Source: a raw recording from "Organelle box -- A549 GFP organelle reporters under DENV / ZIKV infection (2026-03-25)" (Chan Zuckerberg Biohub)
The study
Live A549 human lung adenocarcinoma cells, each well carrying one GFP-tagged organelle marker, were imaged in 3D every 6 hours on a spinning-disk confocal, with Dengue virus, with Zika virus, or uninfected (two replicate wells). The collection records organelles and cell morphology over time under these conditions.

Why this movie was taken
It is one of nine Zika fields with this marker, all from well D1; fields may overlap and are not independent replicates. It was not chosen for what it shows and may be uneventful. Left: GFP-tagged NPM1, a nucleolus marker, as a maximum projection that may not span the cells' whole depth (gamma 0.7; brightest parts can saturate). Right: label-free phase of the same field, one plane. There are 4 frames, at 0, 6, 12 and 18 h after the first; filming began a few hours after virus was added, exact delay and dose not given. Scale 0.353 µm per pixel. No channel reports which cells are infected. Cells can move, divide or detach unseen between frames. Contrast is fixed; bleaching, drift and focus are uncorrected.

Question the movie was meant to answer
In a well given Zika virus, what happens, if anything, to the NPM1-GFP signal, the nuclei and the cells over 18 h, and does it differ from Dengue-infected and uninfected wells?

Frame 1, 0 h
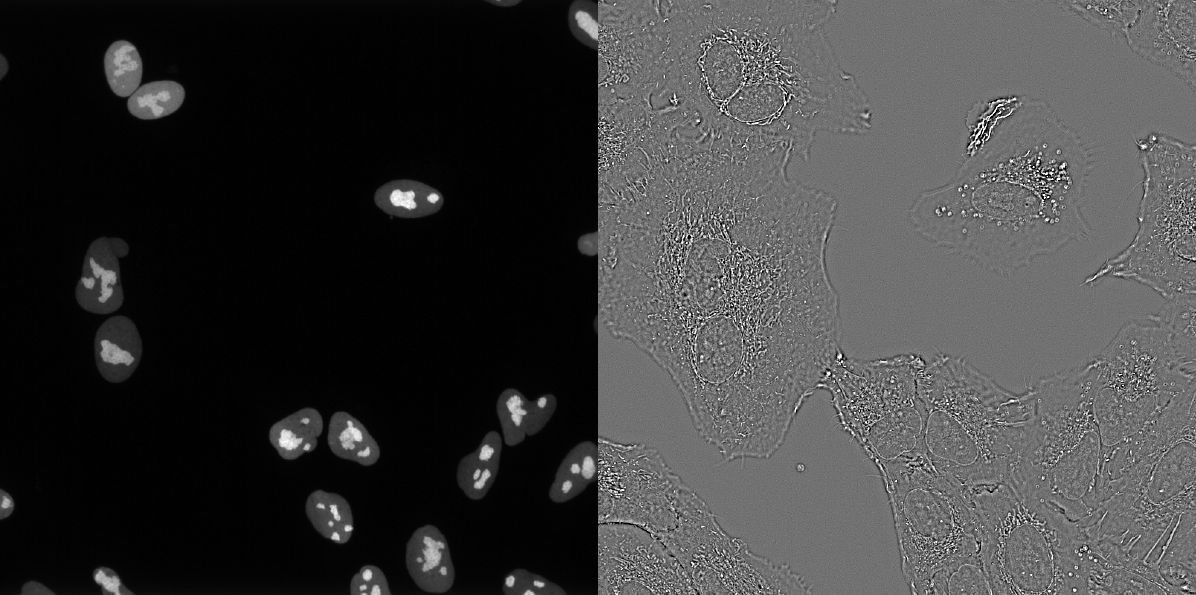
These A549 cells are making ribosomes, and NPM1-GFP marks where the later steps happen. NPM1 forms pentamers that condense with ribosomal RNA and arginine-rich proteins into the granular component, the nucleolus's outer layer, where pre-ribosomal subunits mature. A mobile pool exchanges with the nucleoplasm. In other work, blocking rRNA synthesis makes nucleoli round up, and several stresses release NPM1 into the nucleoplasm. Zika replicates on ER membranes in the cytoplasm, but flavivirus capsid protein can enter nuclei and nucleoli, so the experiment asks whether infection disturbs this compartment or the cell.

At this first frame, a few hours after virus was added, nucleoli look active: most nuclei hold one to several irregular, lobed NPM1 bodies above a dim, even nucleoplasm. Cells differ, though. Two touching nuclei, apparently sharing one granule-ringed cytoplasm, have more nucleoplasmic NPM1 and less contrast with their nucleoli, perhaps from different expression or early stress. Several nuclei are indented or lobed and one carries a small bud, which is common in this aneuploid cancer line and not evidence of infection. The cells are flat and attached, with broad lamellae facing open space. No cell can be called infected, and this frame is only an early post-exposure reference.

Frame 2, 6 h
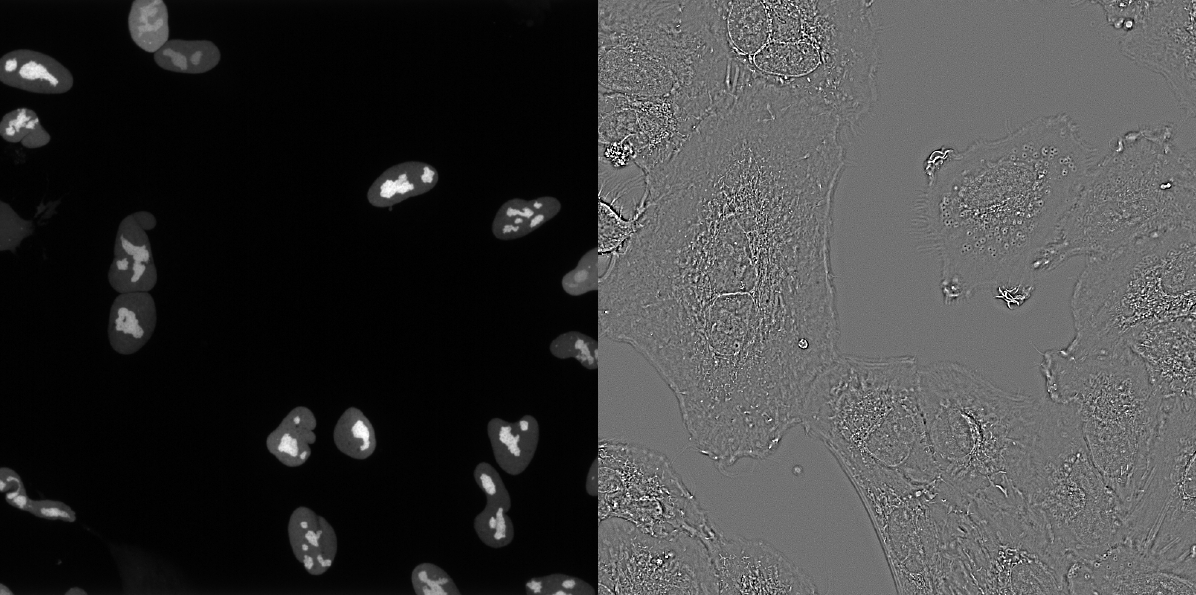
Most nucleoli in view have kept their structure, so the processes that sustain the granular component probably continue, although these frames do not measure ribosome output. In the large cell with stacked nuclei, the upper nucleolus keeps almost the same branched outline and the bud persists. The two nuclei now press together along a flattened face, consistent with a binucleate cell. In the other touching pair, one nucleus has lost more than half its NPM1-GFP while its partner has barely changed. Nucleolus and nucleoplasm dimmed together and the nucleolar share of the signal held near 40%, so this looks like less total protein there, not NPM1 leaving its nucleolus.

One body at the field's edge differs: dim NPM1 fills it without a visible nucleolus, and thin retraction fibres trail from it. Nucleoli disassemble in mitosis, so this is probably a dividing cell that stays anchored; uninfected wells contain similar cells, though stress or death could also disperse NPM1. A second, fainter cytoplasmic haze lies at the lower edge in a flat cell whose nucleus is out of view. The isolated cell keeps bright nucleoli and the round vesicles it already had beside its nucleus at 0 h, now spread more widely; the focal plane has also shifted, and vesicles alone do not indicate Zika. Cells have migrated in, including a new neighbour, with no widespread loss.

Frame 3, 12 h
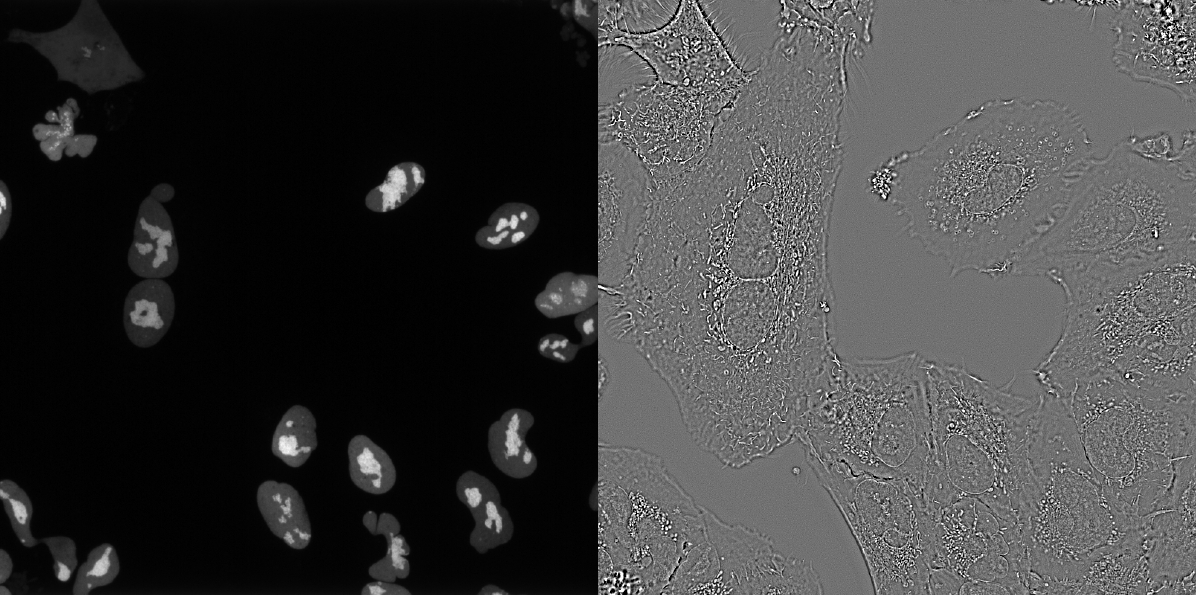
Most cells keep the granular component assembled. In the large cell, one nucleolus holds its branched shape and the other its central hole. The nuclear bud persists on a narrow neck without a nucleolus, perhaps because it holds little or no active rDNA.

Near the upper left, one cell spreads dim NPM1 through its whole angular body, with two small bright clumps left near the middle and fibres tethering its edges. The nuclear barrier has probably gone, and mitosis is the leading reading: uninfected A549 cells in this experiment also stay angular, tethered and diffuse while dividing. Beside it, a deeply multilobed nucleus carries NPM1 as fine specks and weak patches, with nucleoplasm no brighter than in several ordinary nuclei. NPM1 reassembles from small prenucleolar bodies after mitosis, so this may be a faulty mitotic exit, though nucleolar stress could also fragment it. Six-hour gaps prevent matching either to an earlier cell.

Nuclear shape is changing more broadly. Another nucleus, low in the field, folds its lobes around an organelle-packed bay yet keeps a solid nucleolus, so lobing does not require nucleolar failure. Elsewhere, two pairs of nuclear bodies are joined by tapered bridges. Roughly a third of fully visible nuclei are now strongly indented, against about one in eleven at 6 h. A refractile cell shedding dim NPM1 blebs at the upper right edge is probably dying.

The isolated cell still carries many vesicles around its nucleus. Zika could contribute to the abnormal nuclei, but A549 cells also mis-divide spontaneously.

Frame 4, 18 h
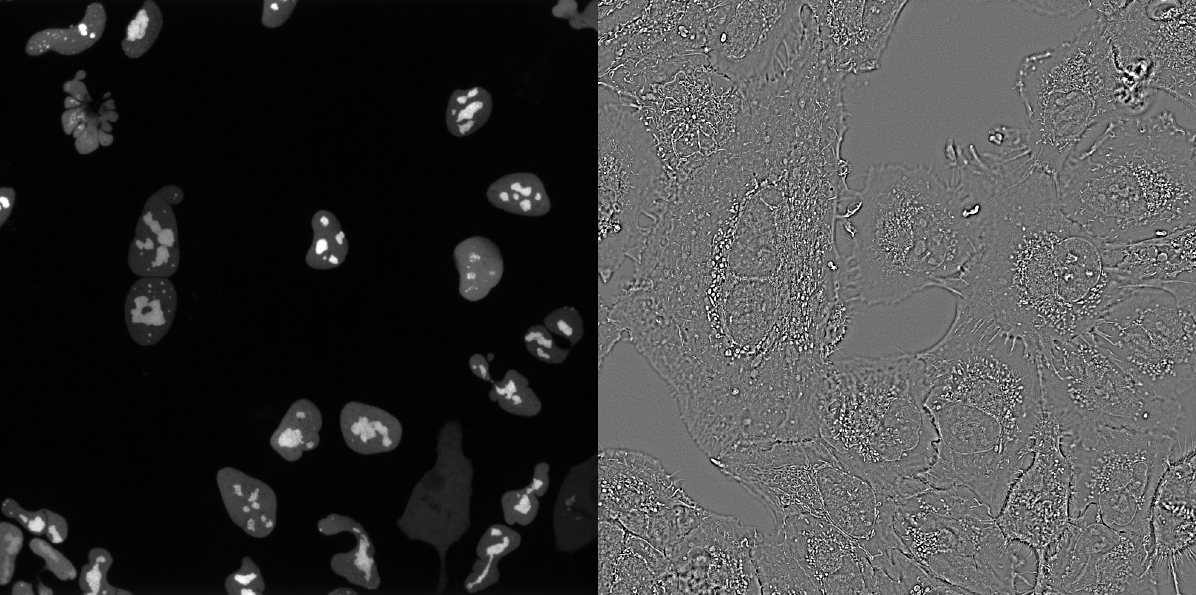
Most A549 cells still sustain a granular component and the sheet is filling in, so nothing here suggests general nucleolar collapse or cell loss. The stacked-nuclei cell keeps large nucleoli, but fine NPM1 specks now dot both nuclei and the bud, most densely in the lower one; vesicles line both.

The upper-left multilobed nucleus has become a rosette of lobes around one centre. If it is the same cell, six hours without recovery argues against a brief mitotic exit, favouring a lasting nuclear defect. Microtubules or a juxtanuclear compartment may shape it. In other work, Zika replication vesicles gather at the microtubule-organizing centre of infected A549 cells (PMC13288479), but infection is unproven here. Deep lobing is now common: about 35-50% of fully visible nuclei are strongly indented.

A kidney-shaped nucleus, probably the one seen earlier at the right, has smaller NPM1 bodies than at 12 h. Its nucleoplasm was already bright when it first came into view, so recent release from nucleoli is not clearly shown. Nearby, a beaded thread joins unequal nuclear lobes, resembling a chromatin bridge.

Two nuclei occupy the earlier diffuse cell's place, possibly daughters. Both carry specks, but their unequal NPM1 levels and shapes weaken that link. Two other cells are diffuse now, and both look mitotic: a bar free of NPM1 crosses each one, as a metaphase plate would, with small NPM1 clumps beside the bar in the cell at the edge. One is drawn out and angular, but so are dividing cells in the uninfected wells. Cells can therefore still enter division late in this series.

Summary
A549 nucleoli are condensates sustained by ribosomal RNA synthesis. NPM1 builds their granular component, exchanges with the nucleoplasm and disperses when nucleoli disassemble in mitosis.

From 0 to 18 h, most nuclei kept bright, irregular NPM1 bodies over a dim nucleoplasm, so nucleolar assembly probably continued. In the large, apparently binucleate cell, the upper nucleolus kept its branched form through 12 h, then looked like blockier pieces at 18 h, when fine specks dotted both nuclei, the lower one most.

Nuclear shape changed more than the nucleoli did. Deeply lobed and bridged nuclei became common by 12 and 18 h; one multilobed nucleus with specks at 12 h was probably the rosette seen at 18 h. Cells filled with dim NPM1 appeared at 6, 12 and 18 h. Both at 18 h are crossed by an NPM1-free bar, as expected of a metaphase plate, so they are probably dividing. One kidney-shaped nucleus had bright nucleoplasm throughout and smaller bodies at 18 h. Cells moved into open space without widespread loss, although one edge cell was probably dying at 12 h.

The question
In this Zika field most nucleoli persisted, with no general NPM1 release. The median contrast between nucleolus and nucleoplasm stayed about 5 to 6-fold, within the range of three fields from the two uninfected wells (about 5 to 7-fold); a second Zika field stayed at 6 to 7-fold. One Dengue field had lower contrast (about 3-fold), but already at its first frame and rising to about 5-fold, so it does not show progressive NPM1 loss. Diffuse, angular cells also occur in the uninfected wells, so they are not a Zika effect.

Nuclear shape did differ. Strongly indented nuclei rose from about 1 in 11 at 0 h to 35-50% at 18 h here, and from 5-20% to about half in the second Zika field. The Dengue field ended at 25-35%, and the uninfected fields stayed mostly below 20% and ended at 10% or less. Touching nuclei blur these counts, cells enter and leave, and each virus is represented by one well, so this is a suggestive association and not proof that Zika lobes nuclei. Without an infection marker, lobed nuclei cannot be matched to infected cells.

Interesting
First, the rosette's lobes surround one centre, and phase at 18 h shows a radial texture there. In other work Zika builds a toroidal replication compartment organised by microtubules and the centrosome (PMC8699624), and in infected A549 cells replication vesicles gather at that centre (PMC13288479). Such a compartment could press or pull on the nucleus; faulty mitosis could also produce the shape. The shape is clear, the cause uncertain. Staining for lamin, tubulin, centrosomes and viral envelope or double-stranded RNA, with mock controls, would separate these.

Second, nucleoli stayed solid in many strongly lobed nuclei. Zika reduced nucleolar NPM1 in infected rat neural progenitors (PMC5709411), but lobing here does not track with such loss. I am fairly sure of the dissociation, less of its meaning. Scoring nuclear shape and NPM1 in cells stained for virus, with nascent-RNA labelling, would test whether infection acts on the envelope first.

Third, a nuclear bud lasted all four frames without a large nucleolus, bridges joined nuclear bodies at 12 and 18 h, and a beaded thread joined unequal lobes at 18 h. These suggest chromosome mis-segregation, with moderate confidence; buds also occur in uninfected wells. DNA, lamin and rDNA FISH, plus imaging every few minutes, would reveal their content and origin.

